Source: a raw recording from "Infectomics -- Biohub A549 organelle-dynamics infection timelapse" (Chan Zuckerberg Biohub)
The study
Live A549 human lung adenocarcinoma cells carrying a fluorescent organelle marker are imaged over time on Mantis, a combined label-free and light-sheet microscope, uninfected or infected with a flavivirus. With this marker the archive holds 30 Zika virus fields (five wells) and 6 uninfected fields (one well).

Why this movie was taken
It is one of many fields collected to follow organelles during infection; nobody chose it for what it shows, and it may be uneventful. Cells received Zika virus at MOI 5. Left panel: fluorescence, green = TOMM20 (mitochondria), magenta = pAL17 (viral infection reporter). From general knowledge, not the record, such reporters are anchored in the endoplasmic reticulum and move into the nucleus once cut by the viral protease. Right panel: label-free phase of the same field, one plane. 61 frames, 30 min apart, from 5 h to 35 h after infection (taking the archive's 'hours post perturbation' as the first frame); 0.227 µm per pixel. Fluorescence is a projection that may not span the whole cell depth, shown with gamma 0.7 and fixed contrast; the brightest parts can saturate. Bleaching, drift and focus are uncorrected.

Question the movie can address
Do the distribution and brightness of the infection reporter, the mitochondria and the form of the cells change over this period, and if so when and in which cells?

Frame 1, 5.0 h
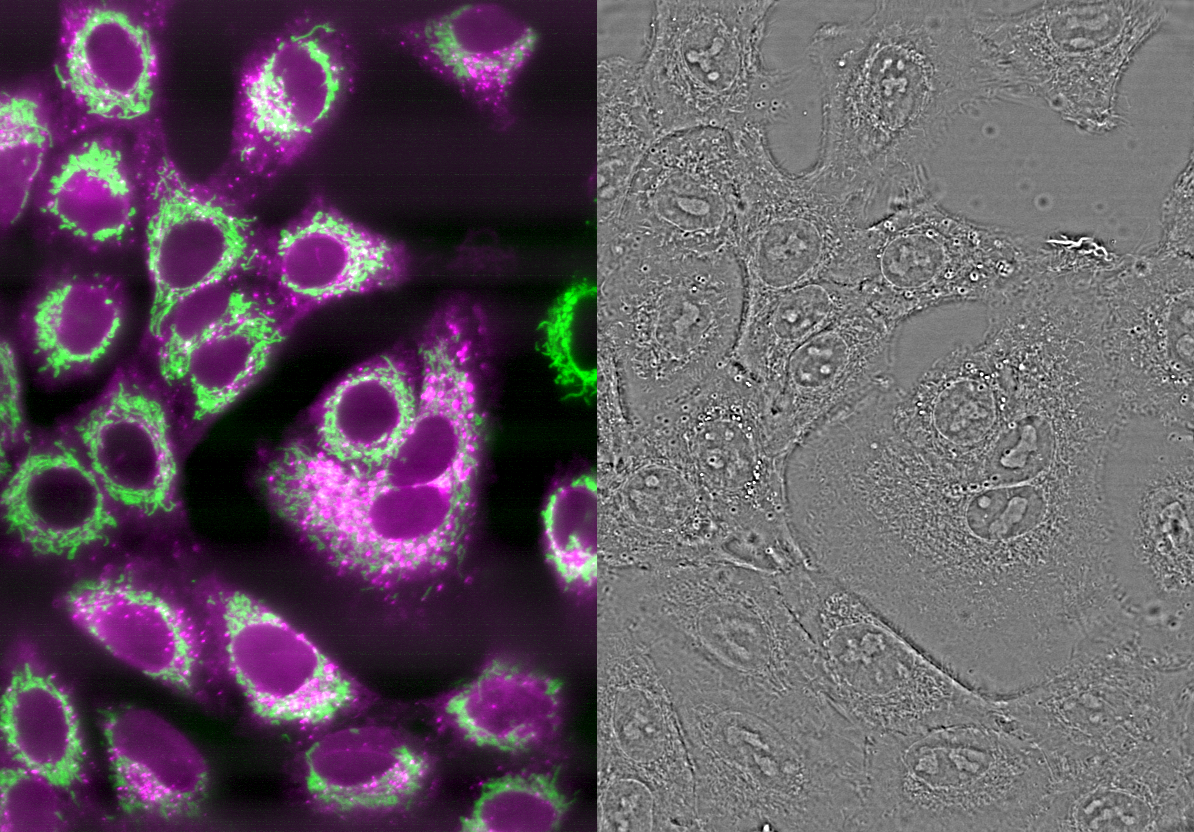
These A549 lung epithelial cells are in the first hours of a Zika virus challenge, and their architecture still looks healthy. TOMM20, an import receptor on the mitochondrial outer membrane, outlines threadlike mitochondria packed around each nucleus. In phase, the cells are flat and spread, with intact nuclear outlines and prominent nucleoli, and several carry refractile droplets or vesicles.

Flaviviruses enter by endocytosis, translate their genome as one polyprotein at the endoplasmic reticulum, and build replication sites from its membranes. The viral NS2B-NS3 protease cuts that polyprotein. If pAL17 works like similar reporters, the protease would also free it from the ER to enter the nucleus, so rising nuclear over cytoplasmic signal would mark productive infection.

At 5 h, pAL17 lies in perinuclear patches and puncta, but many nuclei also hold a moderate, even signal. This is probably baseline leak or uneven expression, though early cleavage cannot be excluded; each cell's later change will be more telling. The very large, spread cell has two abutting nuclei and abundant cytoplasmic reporter, and is probably binucleate. The third nucleus beside them has its own tight mitochondrial ring and dimmer reporter, suggesting a separate, overlapping cell. No cell is visibly rounding or dying.

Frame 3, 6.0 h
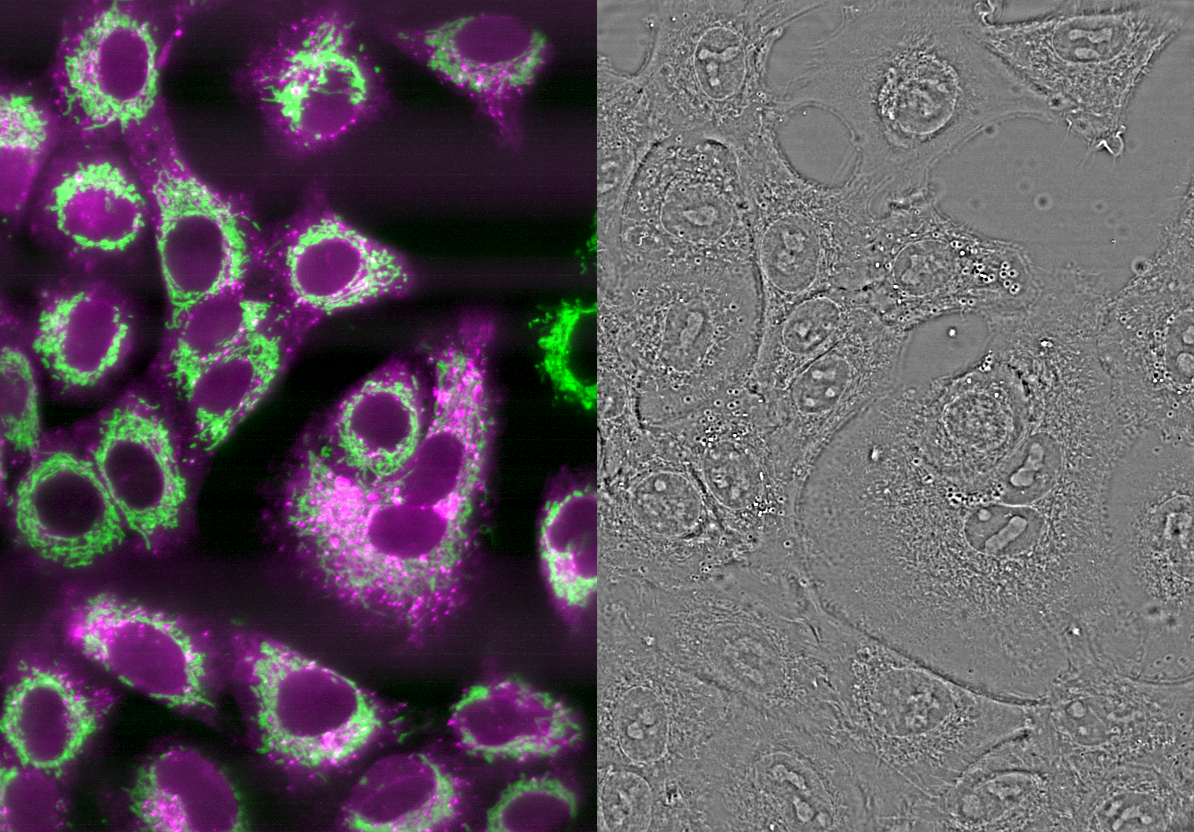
The cells are still moving and rearranging organelles normally, with no sign yet of productive infection. No nucleus gains pAL17 steadily; in the elongated cell below the giant binucleate one, the nuclear signal falls instead. This is the opposite of what protease cleavage should produce, and supports reading the 5 h nuclear signal as baseline, although a change in nuclear height or focus could contribute.

The clearest change is in the upper isolated cell: its body goes from elongated to compact and round in phase, while its mitochondria shift from beside the nucleus to partly overlying it. It keeps a thin spread margin, so it is probably contracting during migration or beginning to round for mitosis; one hour cannot decide.

In the binucleate cell, cytoplasmic pAL17 gathers into coarser clumps near the nuclei, possibly ER or vesicle remodelling, but viral replication sites cannot be inferred from this. Its mitochondria, like most others, remain threadlike.

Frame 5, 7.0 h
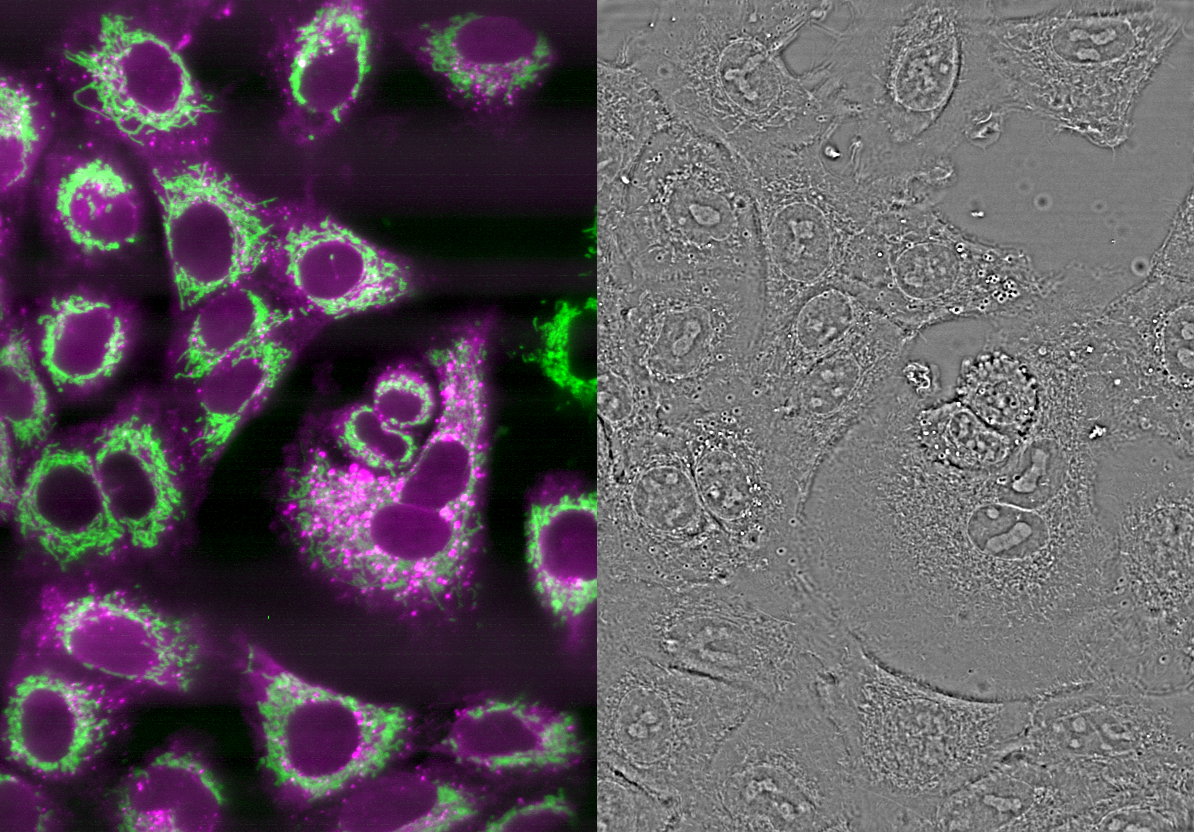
The small cell overlapping the giant binucleate one has divided, so cell-cycle progression continues in at least this cell after exposure to virus. At 6.0 h it has one round nucleus with no distinct nucleoli in phase, probably already prophase. By 6.5 h it is a refractile, constricted, two-lobed body in cytokinesis, and by 7.0 h two daughters press against each other, still compact and refractile, with TOMM20-marked mitochondria around each re-formed nucleus. Both inherit mitochondria, as expected when the network is distributed along with the cytoplasm. This confirms it as a separate cell from the giant one. The nuclear envelope normally opens in mitosis, so pAL17 inside the daughters' nuclei cannot by itself be read as protease cleavage.

The upper isolated cell becomes oval again with one nucleus and visible nucleoli, which favours transient contraction during movement over mitotic rounding. Clumped pAL17 persists in the giant cell, but no interphase nucleus shows a clear, sustained gain, so productive infection is still not evident.

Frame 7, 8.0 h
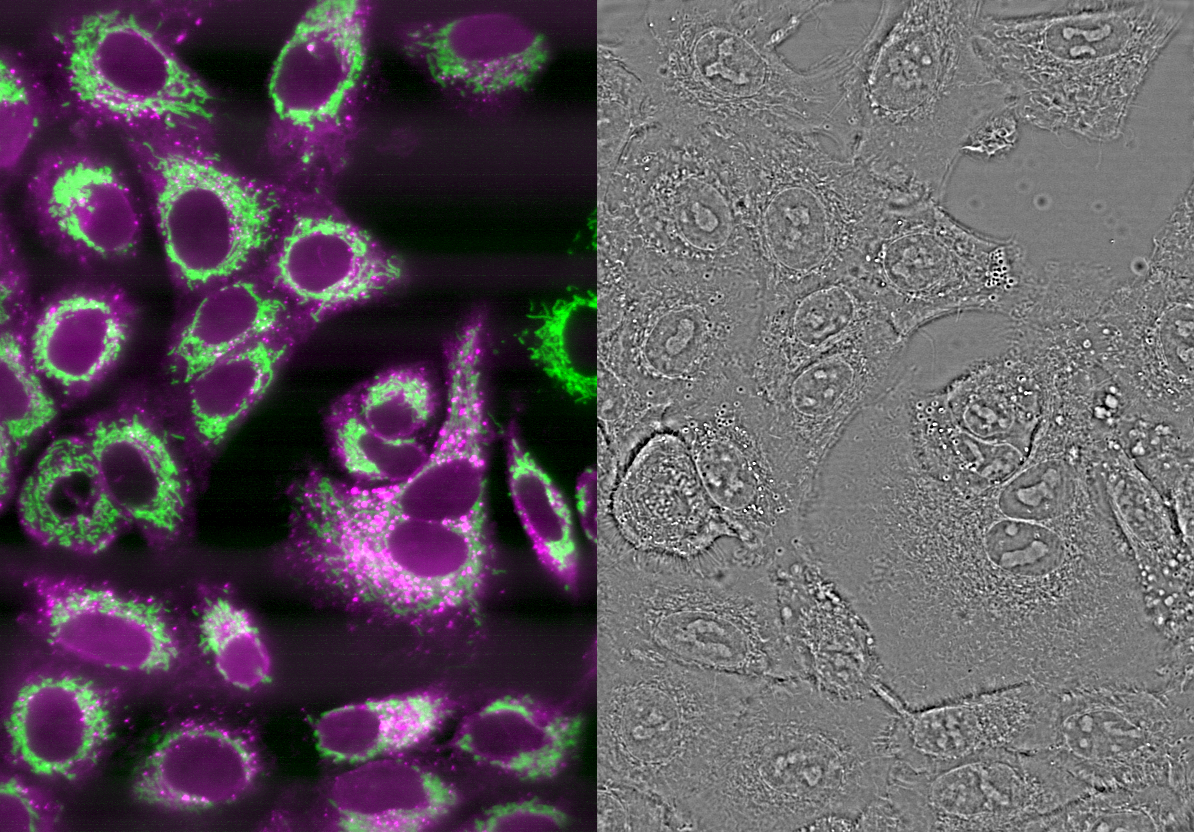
Cells across the field keep entering and completing mitosis, so at this stage exposure to virus has not imposed a general cell-cycle block. The spread, triangular cell below the giant one rounds up by 7.5 h, held by a tail and fine retraction fibres, and by 8.0 h has become two flattening daughters still joined by a thin strand, probably the midbody bridge. The cell to the right of the giant one also rounds and appears to leave two daughters, one cut off by the field edge. The left member of the touching pair on the far left is now round, with mitochondria ringing a dark centre, which suggests early mitosis.

In these rounded cells, pAL17 is low where the nucleus had been, as expected if envelope breakdown disperses the nuclear pool and condensed chromosomes exclude it. One new daughter below the giant cell has a relatively bright nucleus, but reporter recapture after division and its compact shape could explain that. The earlier daughters are spreading and have visible nucleoli again. No interphase nucleus clearly gains reporter.

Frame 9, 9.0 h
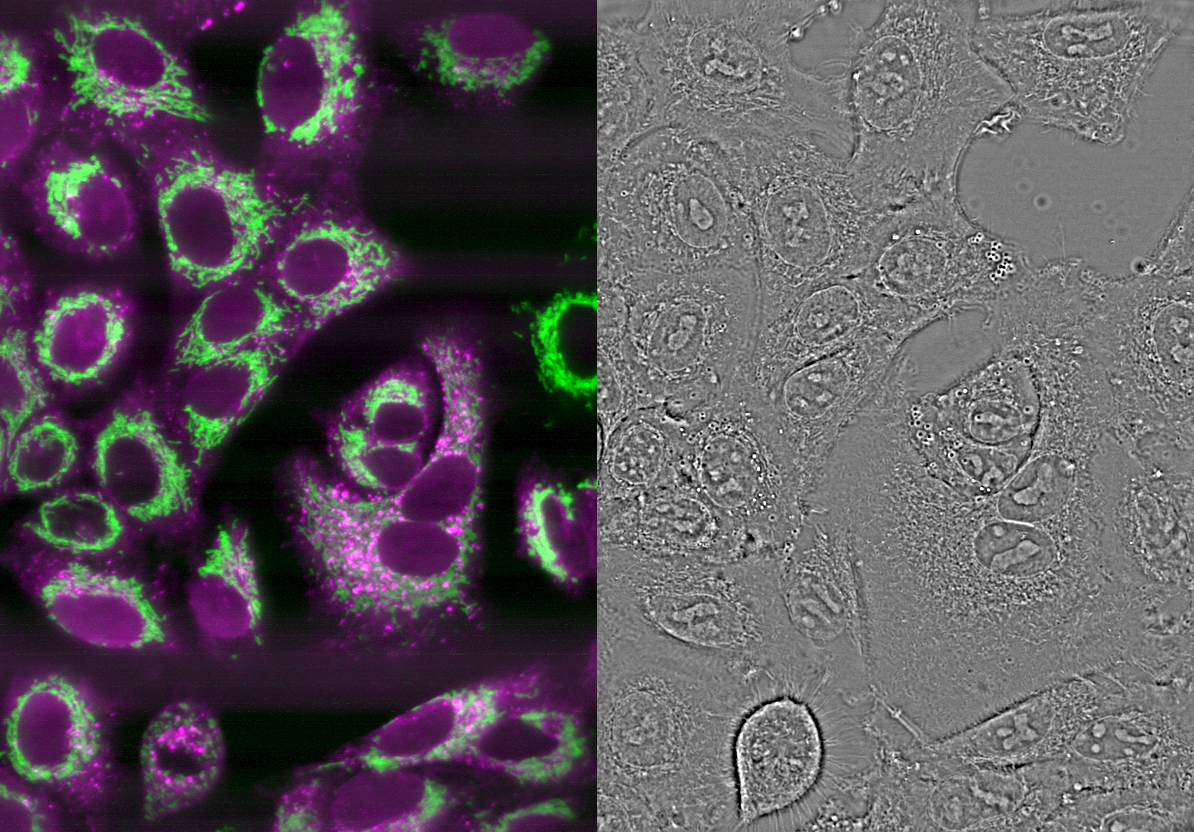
The cells are still dividing and then returning quickly to interphase, so a Zika-imposed cell-cycle block remains unsupported. The rounded member of the far-left pair was indeed in mitosis: it has split by 8.5 h, and by 9.0 h its daughters are flattening, with nucleoli visible and TOMM20-marked mitochondria around both nuclei. A spread cell near the lower edge now rounds up on fine retraction fibres. Its mitochondria are scattered and pAL17 clumps surround a dark centre, probably condensed chromosomes excluding reporter and membranes.

The left daughter below the giant cell spreads, and its nucleus enlarges while the nuclear pAL17 becomes dimmer. This favours the earlier explanation of compactness or post-mitotic recapture over protease cleavage, which should build up nuclear signal.

In the giant binucleate cell, the perinuclear pAL17 haze resolves into discrete puncta while both nuclei stay dim. The reporter may be entering vesicles or lysosomes, or its ER may be remodelling; neither is specific to infection. Its mitochondria stay threadlike.

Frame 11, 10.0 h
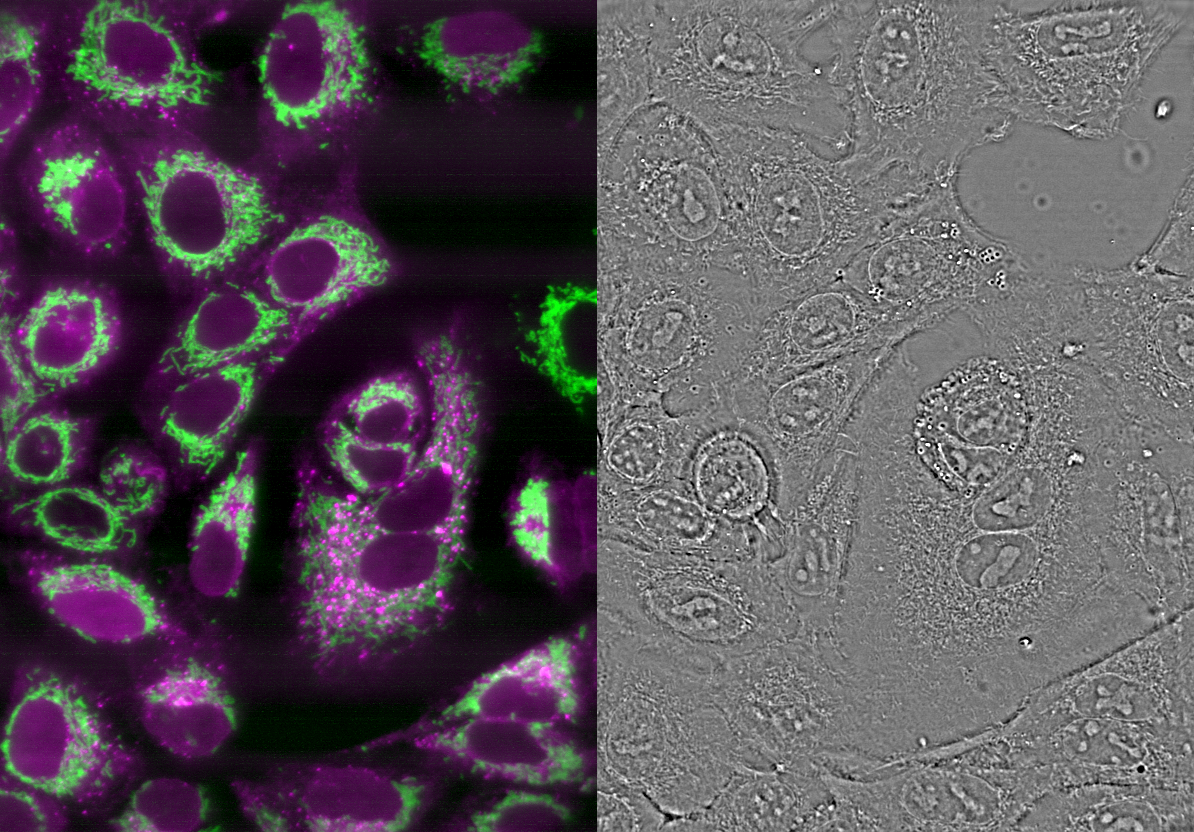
The cells keep cycling at 10 h, but one now gives the first sign of reporter cleavage. In the elongated interphase cell at lower left, nuclear pAL17 starts to climb while the signal around it shrinks to scattered puncta: its nucleus, slightly dimmer than its surroundings at 8 h, is nearly twice as bright by 10 h. The reporter is fading across the field, so bleaching cannot raise a nucleus, and this one keeps its outline and nucleoli in phase. Release from the ER by viral protease fits best, though nothing here labels virus.

The rounded cell near the lower edge finishes dividing by 9.5 h and leaves two flattened daughters, one partly cut off by the field edge. The visible daughter's nucleus is small and dim at 9.5 h, then larger and moderately bright, with clumped reporter and mitochondria on one side. Re-import after the envelope re-forms probably explains that, so it is weaker evidence.

A left-cluster neighbour rounds up on retraction fibres by 10.0 h with dimmer, scattered TOMM20, as expected for early mitosis, though a taller cell may exceed the imaged depth. The two daughters over the giant cell draw into a compact, granule-rimmed pair with intact nuclei, so this looks like contraction. The giant cell's puncta persist while its nuclei stay dim.

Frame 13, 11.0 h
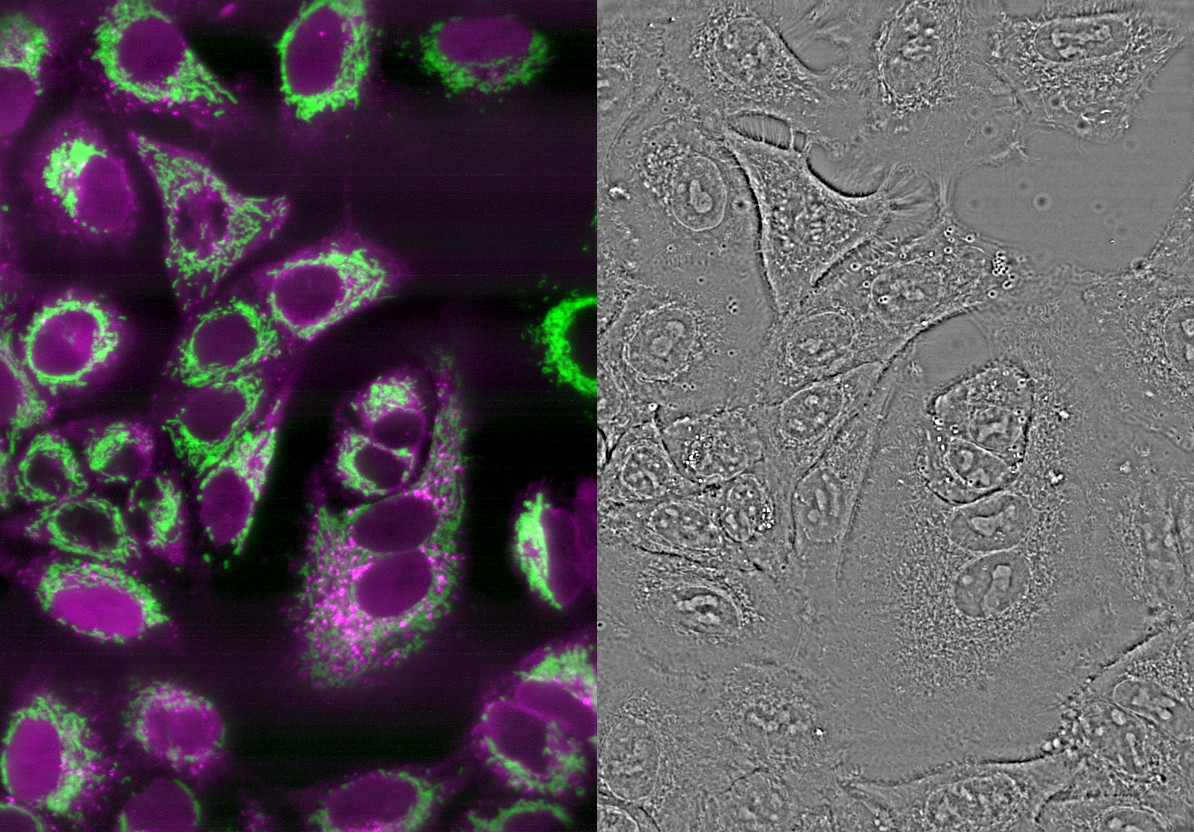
Nuclear pAL17 is now clearly rising in two lower-left interphase cells, about a third of a day into virus exposure, while their neighbours go on dividing. In the elongated cell the nucleus reaches over twice the brightness of its surroundings, and its network signal is reduced to puncta. In the cell at the lower-left edge the nucleus has also overtaken its cytoplasm since 10 h. Gain inside with loss outside, in cells that are not dividing, fits protease release of the ER-anchored reporter.

The rounded cell in the left cluster has two daughters by 10.5 h, which flatten with visible nucleoli by 11.0 h. Their nuclei remain dim in pAL17, so reassembly alone does not give a strong nuclear signal.

An upper neighbour appears to enter mitosis: its smooth nuclear outline, still clear at 10.5 h, is lost by 11.0 h, and threadlike mitochondria extend around and across the irregular central region. It pulls into a triangle on fine retraction fibres, consistent with early mitotic contraction while adhesions still hold its corners.

The daughters over the giant cell become flatter with a less granular rim, supporting reversible contraction rather than death. In the giant cell, pAL17 puncta and threadlike mitochondria persist beside dim nuclei.

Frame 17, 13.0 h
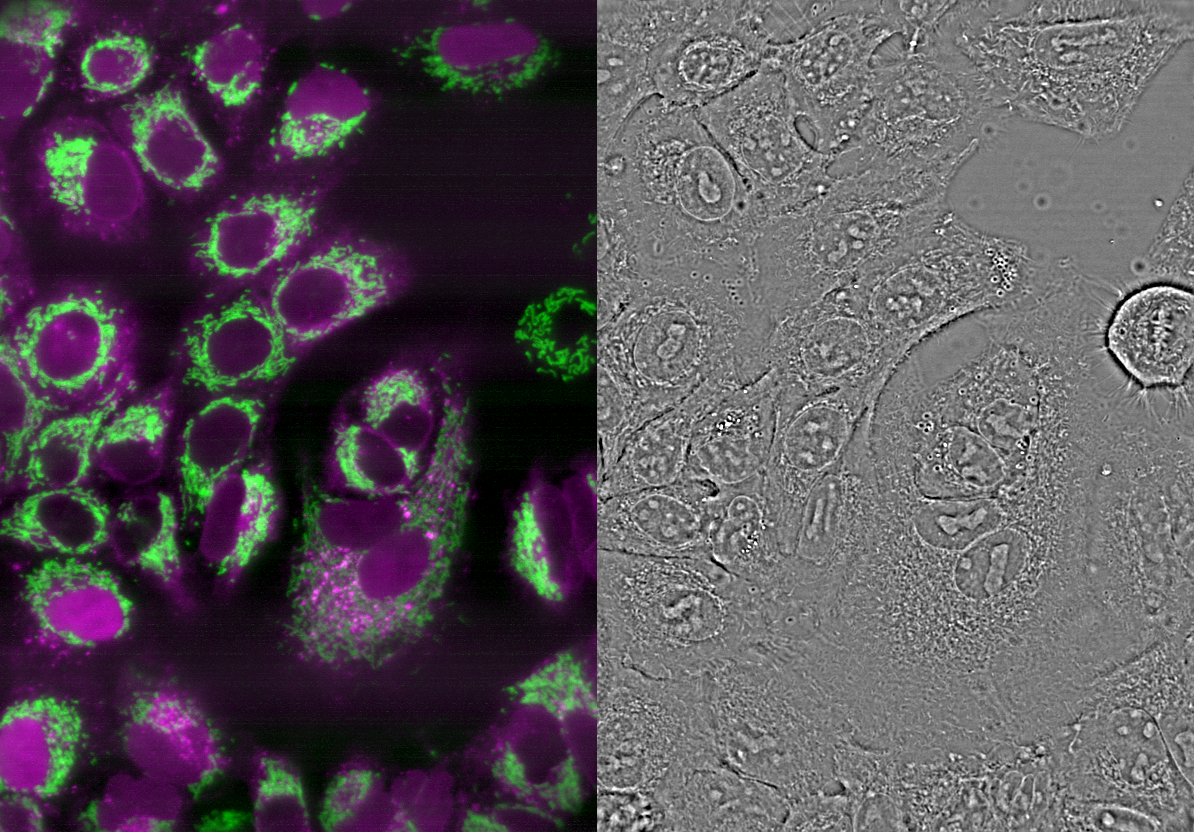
The cells keep dividing through 13 h even as nuclear pAL17 builds in more of them, so Zika exposure still causes no evident cell-cycle block. The triangular upper cell was indeed in mitosis: it leaves two compact daughters by 11.5 h, which spread by 13.0 h, with threadlike TOMM20-marked mitochondria around enlarged, dim nuclei. Its upper-left neighbour contracts at 11.5 h, rounds at 12.0 h and has divided by 12.5 h; a cell at the lower edge also rounds and divides. The right-edge cell is now a refractile dome on retraction fibres, with dispersed mitochondria and a central bar in phase, probably a metaphase plate.

The two lower-left interphase nuclei are now three to four times brighter than their surroundings, and both have few reporter puncta left outside. Such a steady gain over hours is hard to ascribe to focus, so protease activity is the stronger reading.

In the giant cell, pAL17 puncta become sparser and one of its two nuclei brightens while the other stays dim. Release from the ER would fit, but nuclei in one cytoplasm should fill together, so differences in depth or import probably contribute. A nearby lower-left cell gains perinuclear reporter clumps, which need not reflect cleavage.

